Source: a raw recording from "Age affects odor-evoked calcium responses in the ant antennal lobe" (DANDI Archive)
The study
The authors image odour responses in the antennal lobe of living clonal raider ants (Ooceraea biroi) and ask whether odour coding differs between young, nurse-like ants (about two weeks) and older, forager-like ants (about two months).

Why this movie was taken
It is one of many recordings covering five general odorants and two alarm pheromones at 3% or 48%, plus paraffin oil solvent; it was not picked for what it shows. Here an 18-day-old worker (clonal line B; ie1-DsRed, ObirOrco-QF2, 15xQUAS-GCaMP6s) gets 48% 4-methyl-3-heptanol, an alarm pheromone, triggered from 2.4 to 7.4 s. GCaMP6s reports calcium in Orco-positive olfactory sensory axons in the glomeruli. Two-photon, right lobe; up is lateral, right anterior, though the picture may be rotated or mirrored. Top: mean of 4 planes 25-70 µm deep; bottom: 4 planes 85-130 µm deep. Left: fluorescence; right: dF/F against the first 3 volumes (dark grey no change, brighter a rise, black a fall). 40 volumes, 1.21 s apart, 0 to 47.18 s; 0.385 µm per pixel. Only 8 of 33 planes are used. Planes are aligned in x and y, but depth motion remains and can cause flicker or mottling; bleaching is uncorrected.

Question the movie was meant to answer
Does calcium in the glomeruli change around the odour pulse, and if so where, when and for how long?

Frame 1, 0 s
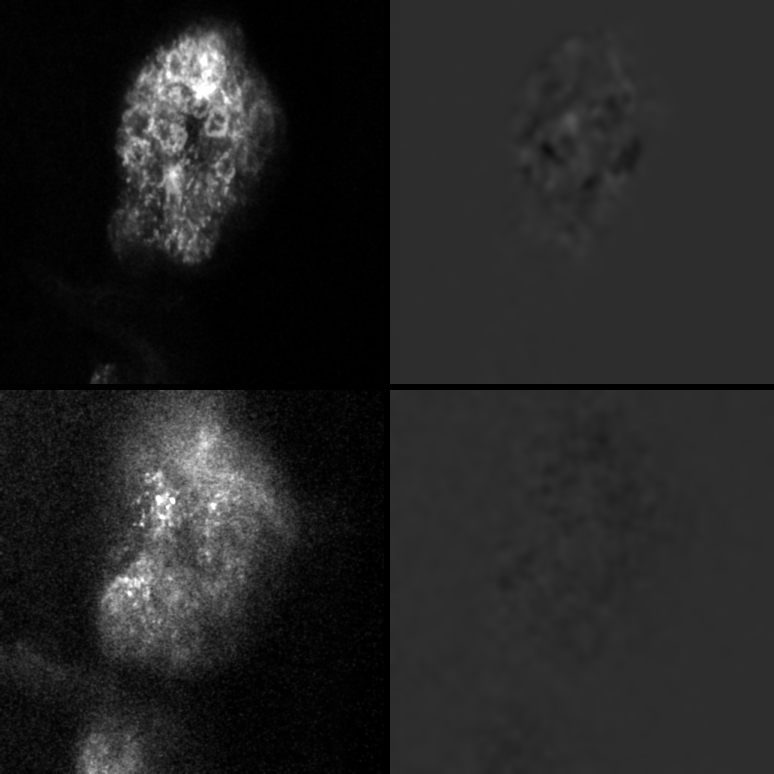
The antennal lobe is the ant's first olfactory relay. Sensory neurons in the antenna, typically expressing one odorant receptor each alongside the co-receptor Orco, send axons here, and in insects generally axons sharing a receptor converge on one glomerulus, where they contact projection neurons and local interneurons. Clonal raider ants have about 500 glomeruli. GCaMP6s sits only in the Orco-positive axons, so it reports input to the lobe rather than its output. When odour opens receptor channels, spikes reach the terminals, calcium enters and GCaMP6s brightens; 4-methyl-3-heptanol should therefore reveal which glomeruli carry this alarm signal, and for how long.

The lobe is now at rest, 2.4 s before the pulse is triggered. In the shallower planes the axons form bright rims around darker cores, outlining many small glomeruli, which suggests that sensory terminals concentrate in each glomerulus's outer shell. This resting glow reflects indicator amount and axon density as well as baseline calcium, so brighter glomeruli are not necessarily more active. Deeper glomeruli are blurrier, probably through light scattering. No glomerulus stands out as active: the weak mottling of rises and falls in the shallow dF/F fits slight depth motion, and this volume is itself part of the baseline.

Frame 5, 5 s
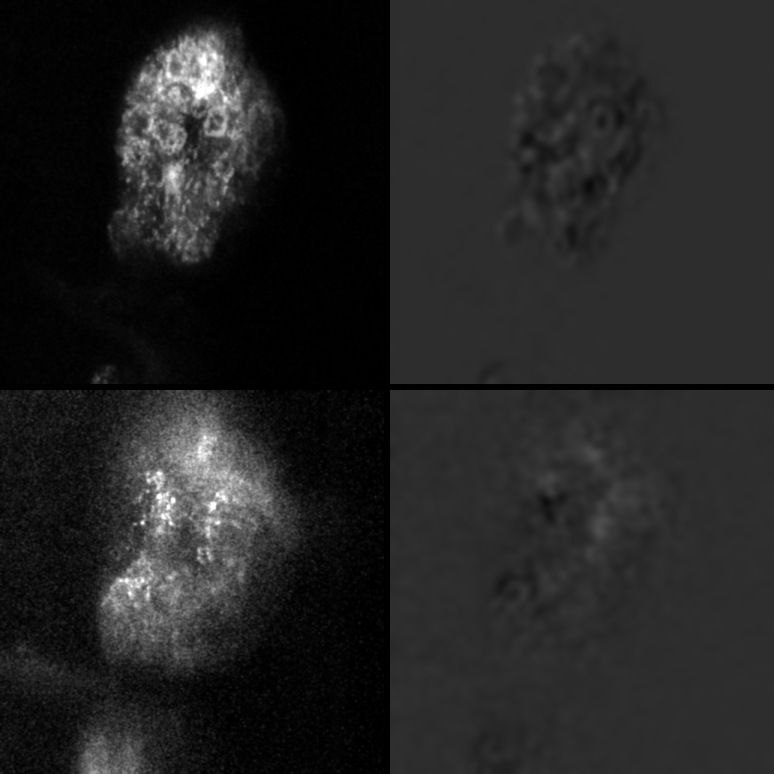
About 2.4 s after the trigger, sensory axons in the deeper lobe may be starting to respond, but depth motion explains the pattern just as well. A faint, patchy rise in GCaMP6s runs along the nominally anterior side of the deep neuropil, absent a volume earlier, and axon puncta there now stand out. If this is calcium, spikes driven by 4-methyl-3-heptanol are reaching those terminals; odour travel to the antenna and the indicator's slow rise could account for the delay.

Against that, a neighbouring group of deep puncta has dimmed at the same time, and the shallow glomeruli show mottled, partly ring-shaped falls that began a volume earlier. Rises beside falls that trace glomerular outlines suggest tissue shifting through the planes, rather than axons being silenced. No shallow glomerulus clearly activates, so the lobe is not broadly recruited so far. A real deep response should strengthen in the same place, then fade after the odour goes.

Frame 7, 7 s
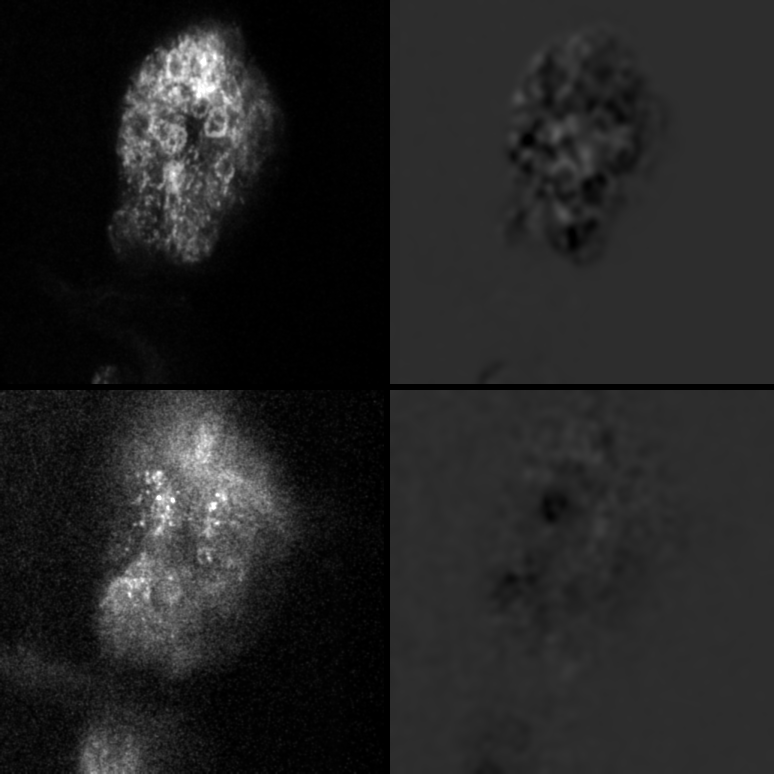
The deep sensory axons have not sustained the possible response seen at 5 s: the rise along the nominally anterior side weakened within one volume and is now almost gone, although the odour command is only just ending. Sustained calcium entry should have held or built up with GCaMP6s, so this counts against an ongoing response there. A brief onset burst that adapted remains possible, but one faint, fading peak cannot establish it.

What grows instead is a mixture of falls and rises. The shallow glomeruli darken in scattered patches around brighter central ones, and two groups of deep puncta dim further. Meanwhile a rounded glomerular outline becomes clearer beside the lower group, as if the lobe is slowly moving through the focal planes. Odour-driven suppression of some axons could also lower calcium, but it would not readily explain this new outline. No glomerulus is yet convincingly activated by 4-methyl-3-heptanol, though motion this large could hide a weak response.

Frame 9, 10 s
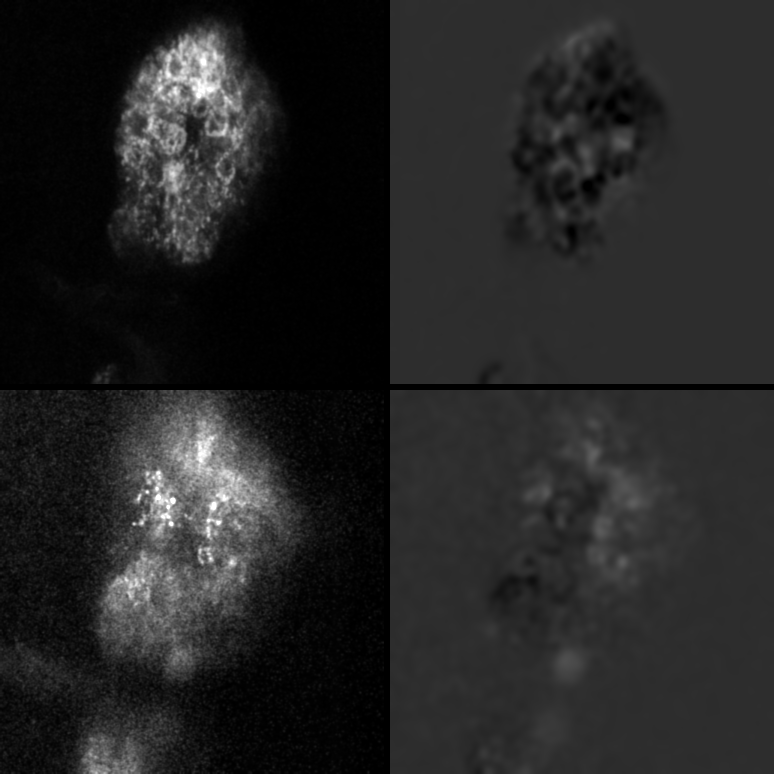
One compact site at the nominally medial end of the deep lobe now behaves like a glomerulus receiving alarm-pheromone input. Within noise at 7 s, its GCaMP6s signal is about half above baseline at 8 s and about 70% above at 10 s, with no matching fall beside it. Calcium entering the clustered terminals of axons sharing one receptor would produce this rounded site roughly 10 µm across, and a single focus fits other work in this ant, where alarm pheromones activated only a few glomeruli. A faint outline already lay there at rest, so the glomerulus seems to brighten in place rather than arrive. Its onset some 5 to 6 s after the trigger is late, probably through slow odour delivery, though some drift remains possible. A second, much dimmer patch farther medially, beyond the lobe's edge, rises at the same time.

The rise along the anterior side of the deep neuropil also returns, patchier and stronger than at 5 s, but axon puncta sharpen and rearrange with it. Shallow falls deepen too, while the lateral rim brightens. Tissue movement probably dominates these changes. If the medial focus reflects calcium, it should decay in place as odour clears.

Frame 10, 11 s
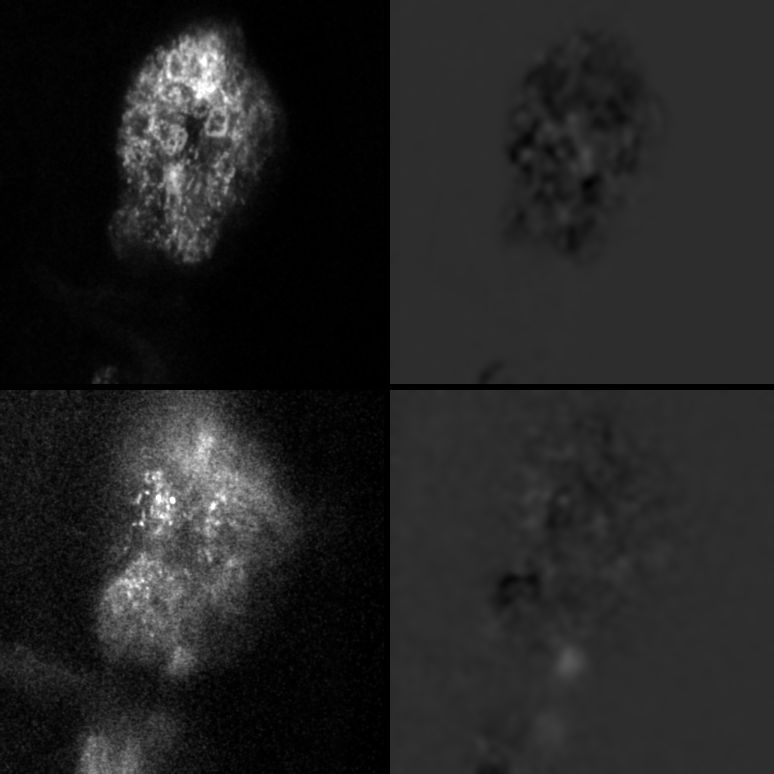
The medial focus in the deep lobe now separates from the tissue movement around it, which strengthens the case for a glomerulus receiving 4-methyl-3-heptanol input. Its GCaMP6s rise reaches about 80% over baseline, slightly above its 10 s level, while the patchy rise along the nominally anterior side collapses within one volume and the axon puncta there blur again. Calcium clearing from many glomeruli and GCaMP6s unbinding it would probably take longer, so the anterior rise looks like a brief excursion in depth. The shallow lobe supports this: its lateral rim brightening has gone and most falls have softened.

The focus persists nearly 4 s after the odour command ended and has not shifted measurably, perhaps through lingering odour, prolonged spiking or slow indicator decay. The second, fainter patch farther medially has also held, at roughly 60% over its much dimmer baseline, although everything else swung. It could be a second responding structure or scattered light from one outside these planes; the picture cannot tell which. The dimmed lower group of deep puncta remains dark, so the lobe has not fully returned to its baseline position.

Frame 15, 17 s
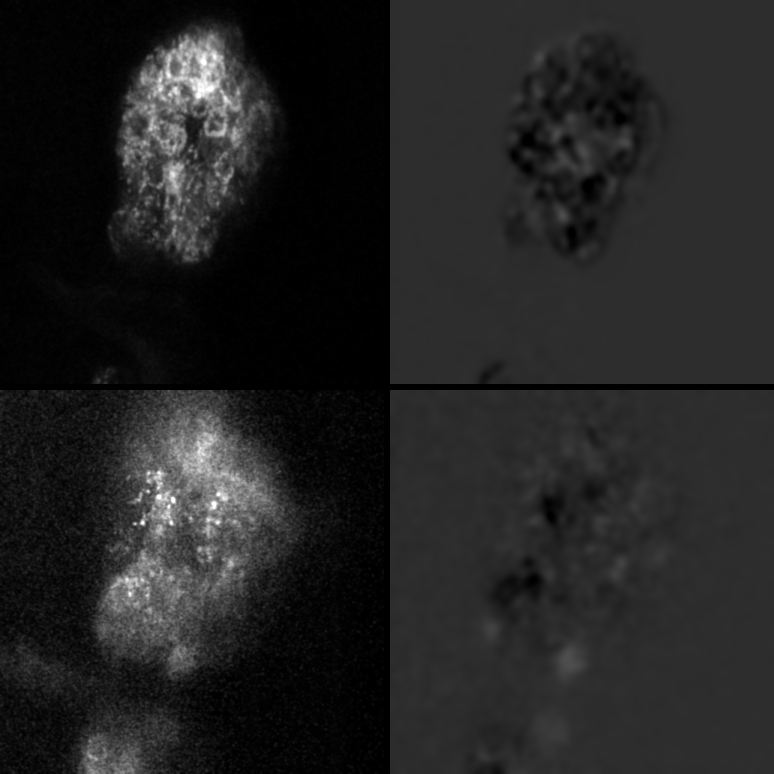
The medial glomerulus stays active-looking nearly 10 s after the odour command ended. Its GCaMP6s rise eases from about 80% at 11 s to about 70% and holds there, in the same place, through 17 s. Slow indicator decay alone would probably have cleared more of it, so lingering odour or prolonged firing probably keeps calcium entering these terminals. In another young worker given the same odour, compact rises also began at about 7 to 10 s and lasted some 10 s or more, so a late, long response is not peculiar to this ant. The fainter medial patch stays up in parallel.

Around the focus, the lobe mostly appears to be shifting. By 13 s the shallow falls have deepened again, both groups of deep puncta have dark patches, and a small ring of axon puncta, probably a glomerular outline, has sharpened; this ring and the falls largely persist. A thin rim along the nominally anterior shallow edge also fits displacement better than widespread silencing of axons. The shallow glomeruli are now arranged much as they were at 6 to 7 s, when the focus was still at baseline, so displacement of the lobe is a poor explanation for the focus itself.

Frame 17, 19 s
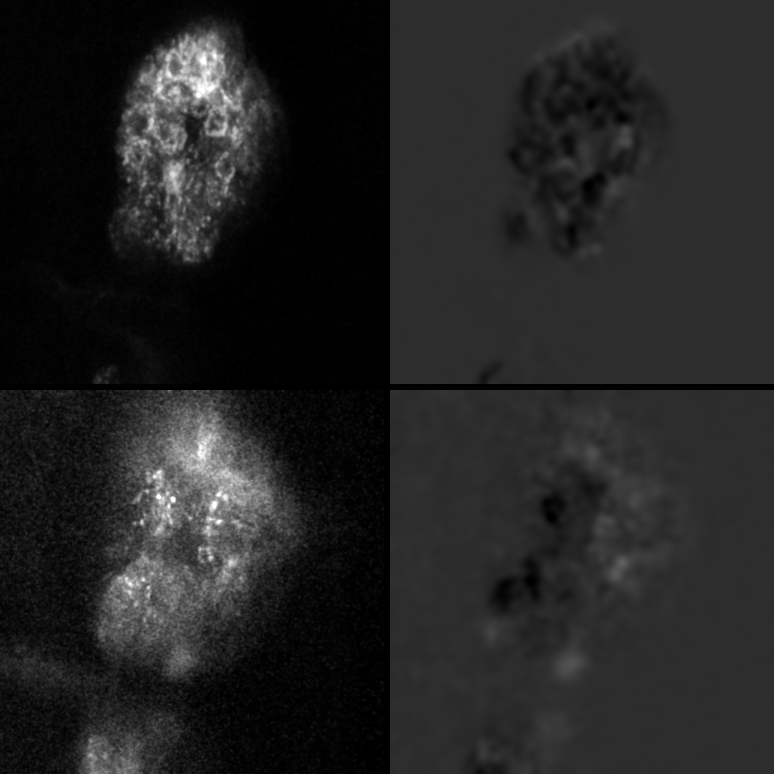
The lobe has moved back toward the position it took at 10 s, and this recurrence supports tissue movement over calcium for the nominally anterior rise. At 18 s only one spot of the deep anterior neuropil is up; by 19 s a patchy rise spreads along that side while axon puncta there sharpen into lines. In the same volume the shallow lateral rim brightens again as at 10 s, although the shallow falls now turn more even instead of deepening. Terminals responding to 4-methyl-3-heptanol have no obvious reason to switch on together some 12 s after the odour command ended. Antennal or gut muscles or haemolymph pumping could be shifting the brain, but none is visible here.

The medial focus does not brighten with this shift. Its GCaMP6s rise is back near its maximum at 18 s, over 80%, and at 19 s is about 74%, close to its level since 11 s, with a slip of little more than 1 µm medially. Calcium in these terminals therefore appears to have plateaued for about 10 s, independently of the quick swings, which favours prolonged input there.

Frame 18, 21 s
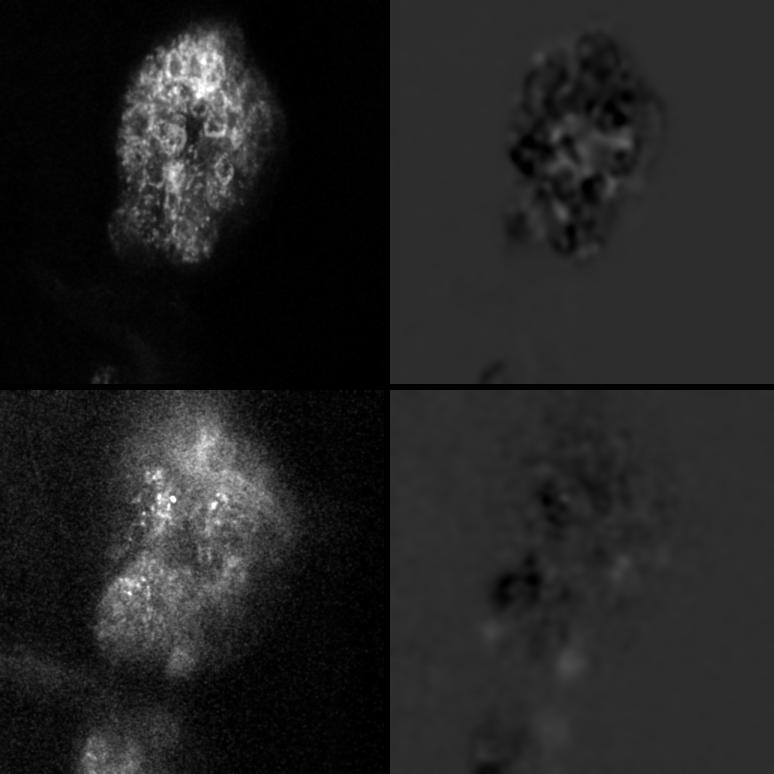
The deep lobe has swung back out of its 19 s position, and the anterior axons' apparent rise went with it. Within one volume that rise shrinks to one weak spot, and the rows of axon puncta there blur. The shallow glomeruli change at the same time, with central patches brightening among darker neighbours, much as at 7 s. The same rise and collapse occurred at 10 to 11 s. Calcium clearance and GCaMP6s unbinding would hardly be this abrupt across many terminals, so repeated depth movement remains the better explanation.

The medial focus keeps its position but its rise drops from about 74% to 59%, below its plateau for the first time, about 13 s after the odour command ended. This is far milder than the anterior collapse and may be the start of calcium clearing after 4-methyl-3-heptanol, though one volume cannot establish a trend. The dark lower group of deep puncta and the small rise beside it persist, so part of the lobe remains displaced.

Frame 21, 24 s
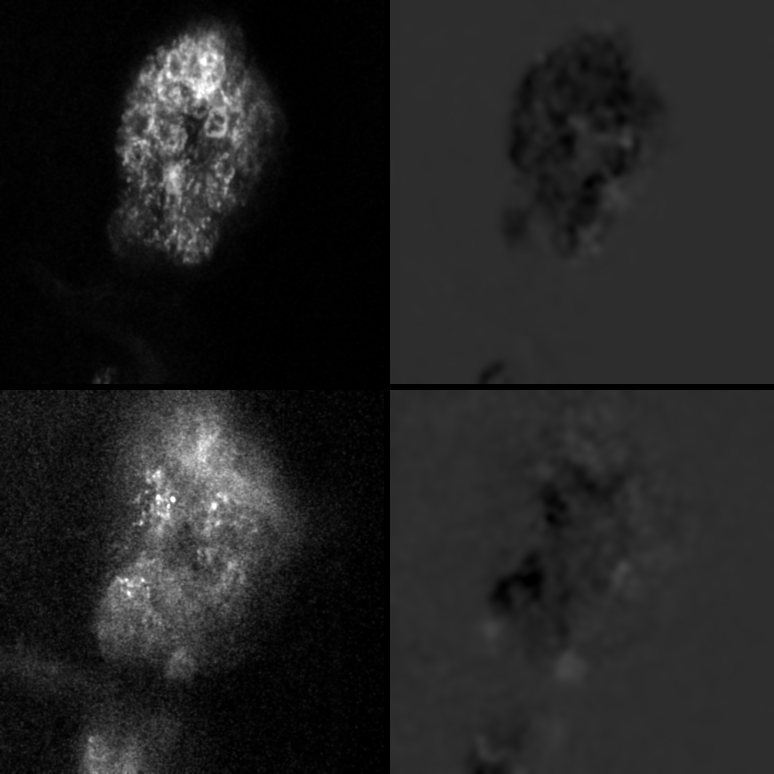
The medial deep glomerulus appears to be losing calcium slowly: its GCaMP6s rise, 59% at 21 s, falls to about 47% by 23 s and is about the same at 24 s, almost 17 s after the odour command ended. It shifts less than 2 µm at 24 s and keeps a rounded outline. A gradual decline in place after a 10 s plateau fits input from 4-methyl-3-heptanol fading as odour leaves or firing subsides; this is slower than the indicator alone should clear, so some input probably continues. The fainter patch farther medially declines in step, from about 54% to 37%, and is still above its baseline at 24 s although it is hard to see. Such parallel change suggests a shared source, either co-activated terminals or scattered light.

Elsewhere the lobe moves again. The shallow central rises fade by 22 s, and at 24 s the falls merge into a more even darkening while the lower deep puncta dim further. Bleaching may add to this, but it would not deepen within one volume. No new glomerulus is convincingly recruited.

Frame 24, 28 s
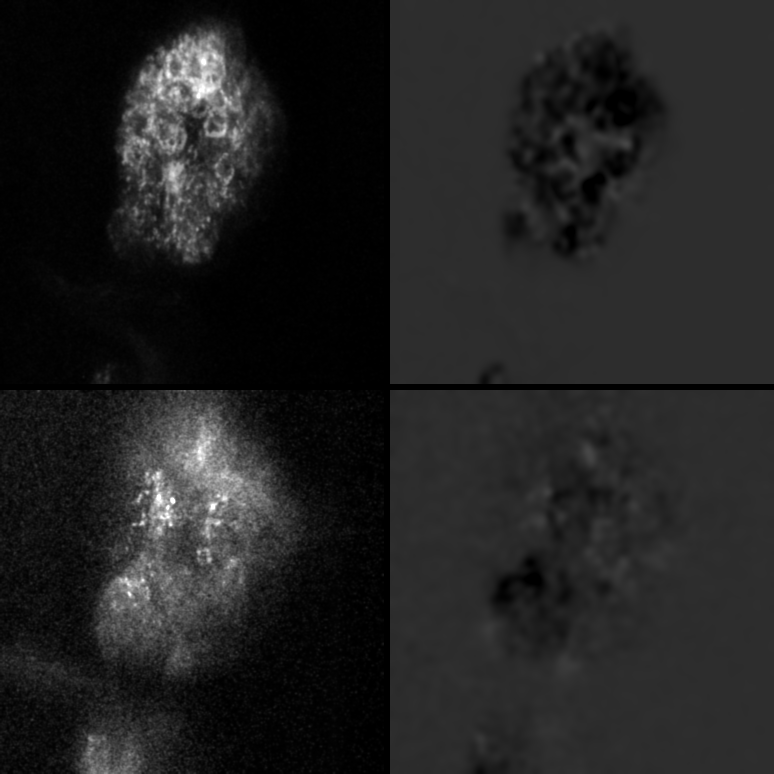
The medial glomerulus keeps losing its GCaMP6s rise step by step, which fits calcium clearing after the odour. The rise is about 42% at 25 s, 35% at 27 s and 24% at 28 s, when a dimmer bump still marks the glomerulus in the raw fluorescence. No single volume accounts for the loss. The faint patch farther medially falls over the same volumes, to about 22%.

The lobe is also moving, so displacement may sharpen the last step. Darkening spreads around the lower deep puncta and the small rise beside them weakens, while the upper deep group recovers and axon puncta on the nominally anterior side sharpen into rows. Opposite changes in neighbouring axons fit a tilt or uneven shift through the planes. Shallow glomeruli agree, with falls breaking into darker patches around brighter central ones. Even so, the focus has declined steadily since about 21 s through several swings in both directions, which a response to 4-methyl-3-heptanol ending slowly explains more simply than movement.

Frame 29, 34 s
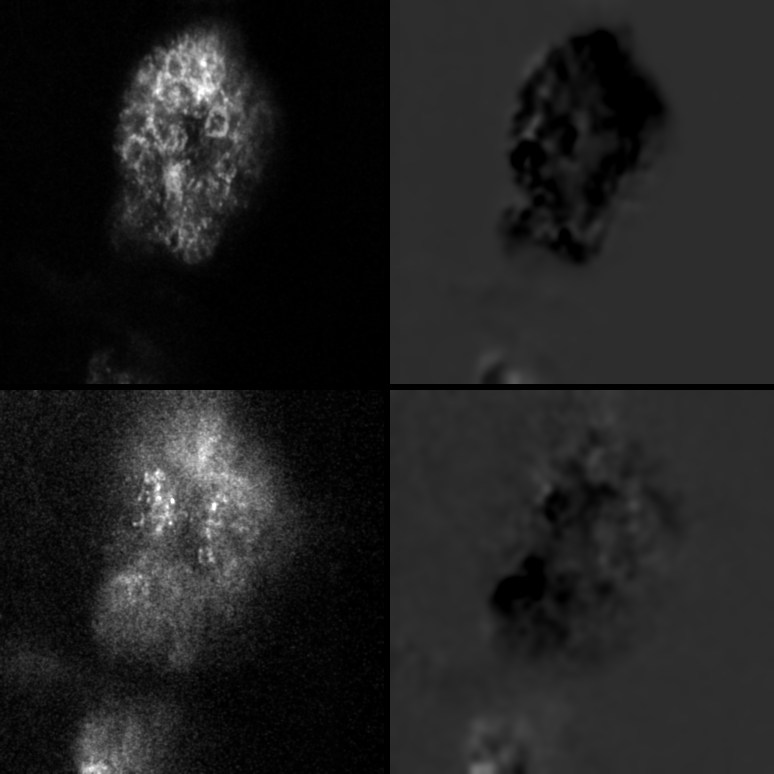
The medial glomerulus completes its slow return to baseline, then the whole lobe shifts abruptly about 26 s after the odour command ended. Its GCaMP6s rise falls from about 24% at 28 s to 21% at 29 s, 8% at 30 s and nothing measurable by 33 s. The shallow falls soften at 29 s, but mottling is back at 30 s and grows to 33 s, when the shallow glomeruli are arranged much as they were at 12 to 16 s. The focus was strong in that arrangement then and is absent now, so its rise and loss are better explained by calcium driven by 4-methyl-3-heptanol than by position. The lower deep puncta recover only slightly, and the small rise beside them persists.

At 34 s, within one volume, most shallow glomeruli darken, especially along the nominally anterior edge, and the lower deep puncta dim strongly. At the same time, separate labelled tissue medial to the lobe brightens in both depth ranges, its puncta newly sharp, while the faint band beside it blurs. Simultaneous shutdown of sensory axons would not bring that tissue into focus; movement, perhaps muscular, probably did. No glomerulus shows a new response.

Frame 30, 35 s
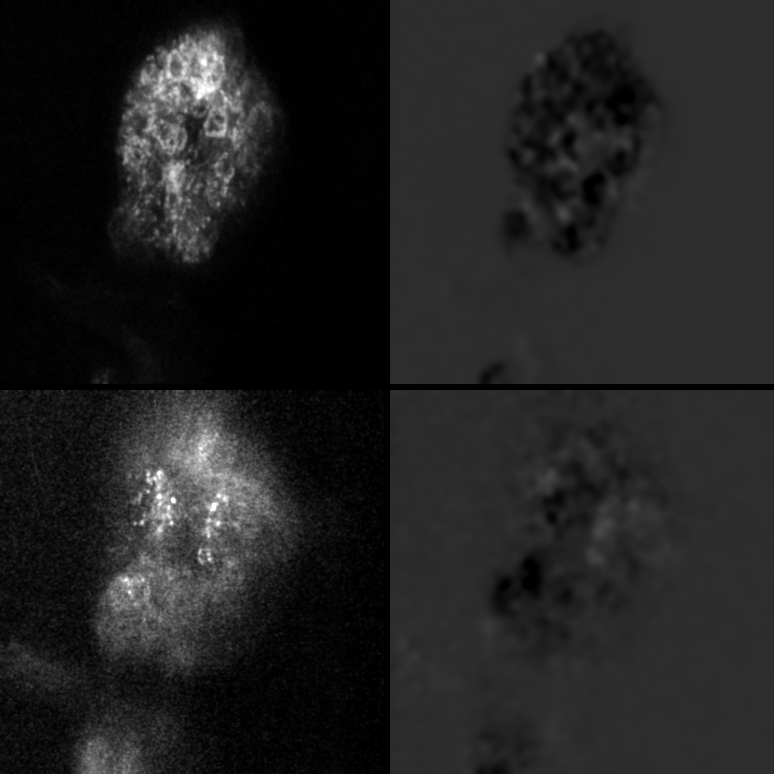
The lobe rebounds within one volume from most of the abrupt shift at 34 s, so that widespread darkening was a brief displacement rather than sensory axons falling silent. Glomeruli along the nominally anterior shallow edge regain their outlines, and the broad fall there breaks into mottling. The separate labelled tissue medial to the lobe blurs again as the faint band beside it returns, and the lower deep puncta partly recover. Such coordinated reversal across unrelated structures fits a muscular twitch or similar movement, though its source is not visible.

The return is incomplete: dark patches remain in both depth ranges. A weak, patchy rise reappears along the anterior side of the deep neuropil, where puncta again sharpen into a row ending in a small ring. It resembles the rises at 10 and 19 s, and recurring some 28 s after the odour command ended, it further favours repositioning over a response to 4-methyl-3-heptanol. The medial candidate glomerulus shows no renewed rise.

